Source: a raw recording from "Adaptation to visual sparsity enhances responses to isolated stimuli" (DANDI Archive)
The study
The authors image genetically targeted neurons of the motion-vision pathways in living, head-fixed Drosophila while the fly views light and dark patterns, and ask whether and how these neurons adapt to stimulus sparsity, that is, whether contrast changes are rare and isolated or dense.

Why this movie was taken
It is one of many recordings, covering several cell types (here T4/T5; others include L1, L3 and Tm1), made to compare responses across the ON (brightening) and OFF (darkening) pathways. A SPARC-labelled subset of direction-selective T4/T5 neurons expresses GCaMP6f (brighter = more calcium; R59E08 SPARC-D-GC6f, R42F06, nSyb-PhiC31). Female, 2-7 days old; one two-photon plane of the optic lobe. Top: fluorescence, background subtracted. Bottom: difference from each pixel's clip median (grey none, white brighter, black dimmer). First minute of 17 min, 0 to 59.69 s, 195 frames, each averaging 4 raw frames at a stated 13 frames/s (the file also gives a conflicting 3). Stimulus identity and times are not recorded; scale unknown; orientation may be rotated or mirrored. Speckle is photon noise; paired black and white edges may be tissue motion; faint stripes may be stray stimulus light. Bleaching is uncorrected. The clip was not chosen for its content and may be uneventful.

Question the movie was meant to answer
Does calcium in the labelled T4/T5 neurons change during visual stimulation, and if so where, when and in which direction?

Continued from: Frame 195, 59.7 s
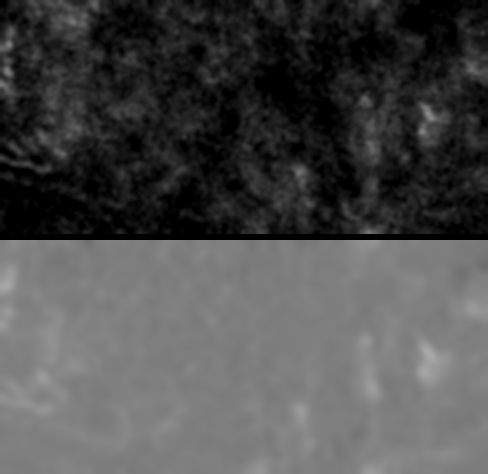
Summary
T4 and T5 neurons compare brightness changes at neighbouring points in space. In other work, motion in a cell's preferred direction depolarises it and admits calcium, which GCaMP6f reports here. The labelled neurites mostly rested at low calcium, with local transients from about 1 s. Calcium then swept from the near-side flank across the dark gap to the far edge at about 11.7 to 14.5 s, and again at 24.0 to 26.8 s. After near-silence at 31.4 s, it crossed in the opposite order at 32.6 to 36.0 s and about 45.2 to 48.3 s. Between flank and gap the two directions used separate, parallel bands of neurites. Matching stages of same-direction sweeps were about 12.3 s apart, and at 58 to 59.7 s the neurites that had preceded the first sweep lit again, about 49 s later. This suggests a repeating stimulus cycle, probably edges crossing a retinotopic map in two directions. Some sites cleared calcium in under a second, whereas others stayed raised for seconds, including a near-side pair at 17 to 22 s and, more weakly, 36.3 to 44.6 s.

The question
The movie answers this partly. Calcium clearly changes in labelled neurites on both sides of the gap, almost always as a rise from rest followed by a return. The 18.5, 33.8 and 37.5 s frames show strong local rises, against near-rest at 0.0 s; the sequences at 11.7 to 14.5, 24.0 to 26.8, 32.6 to 36.0 and 45.2 to 48.3 s show the spread. I saw no convincing drop below rest, though dim baselines could hide one. The repeated order suggests visual drive, and another T4/T5 fly of the same dataset shows sweeps in the same two orders with midpoints within about 0.2 s of these, which a shared stimulus programme explains and spontaneous activity would not. A second such fly shows no clear sweeps, and without stimulus times the link remains inferred. T4 cannot be told from T5, nor ON from OFF, and sparsity adaptation cannot be judged.

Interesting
1. Calcium persistence differs by event at one site. The bouton-like cluster beyond the gap clears within about a second after 25.8 s. After its peak at 33.8 s it drops to about a third within a second, then holds that level until about 37.8 s while its stalk rises a second time, peaking near 36.5 s. Renewed input could explain this. The difference is fairly sure, the cause is not. Voltage imaging with timed stimuli, in cells identified by stack, would test it.

2. A hooked process and a separate compact patch rise and fall together, peaking at about 20 s and returning weakly from 36.3 to 44.6 s. They follow the first sweep of each direction but not the second, so the paired sweeps may carry edges of opposite polarity. Two layers, or two cells viewing one region, could share the drive. Confidence is moderate for the pairing and low for polarity. Layer markers and receptive-field mapping with ON and OFF edges would test it.

3. The two sweep directions occupy adjacent bands between flank and gap, sharing 13 to 20% of their active area, against about 60% for same-direction sweeps. Lobula plate layers of opposite preferred direction (PMC5582866) would produce this. Beyond the gap, however, the first sweep of each direction lights the same bouton-like cluster, so not every site separates direction. Confidence is fairly high for the bands and moderate for the layer reading. A layer counterstain, with edges in several directions compared with shuffled flashes, would test it.

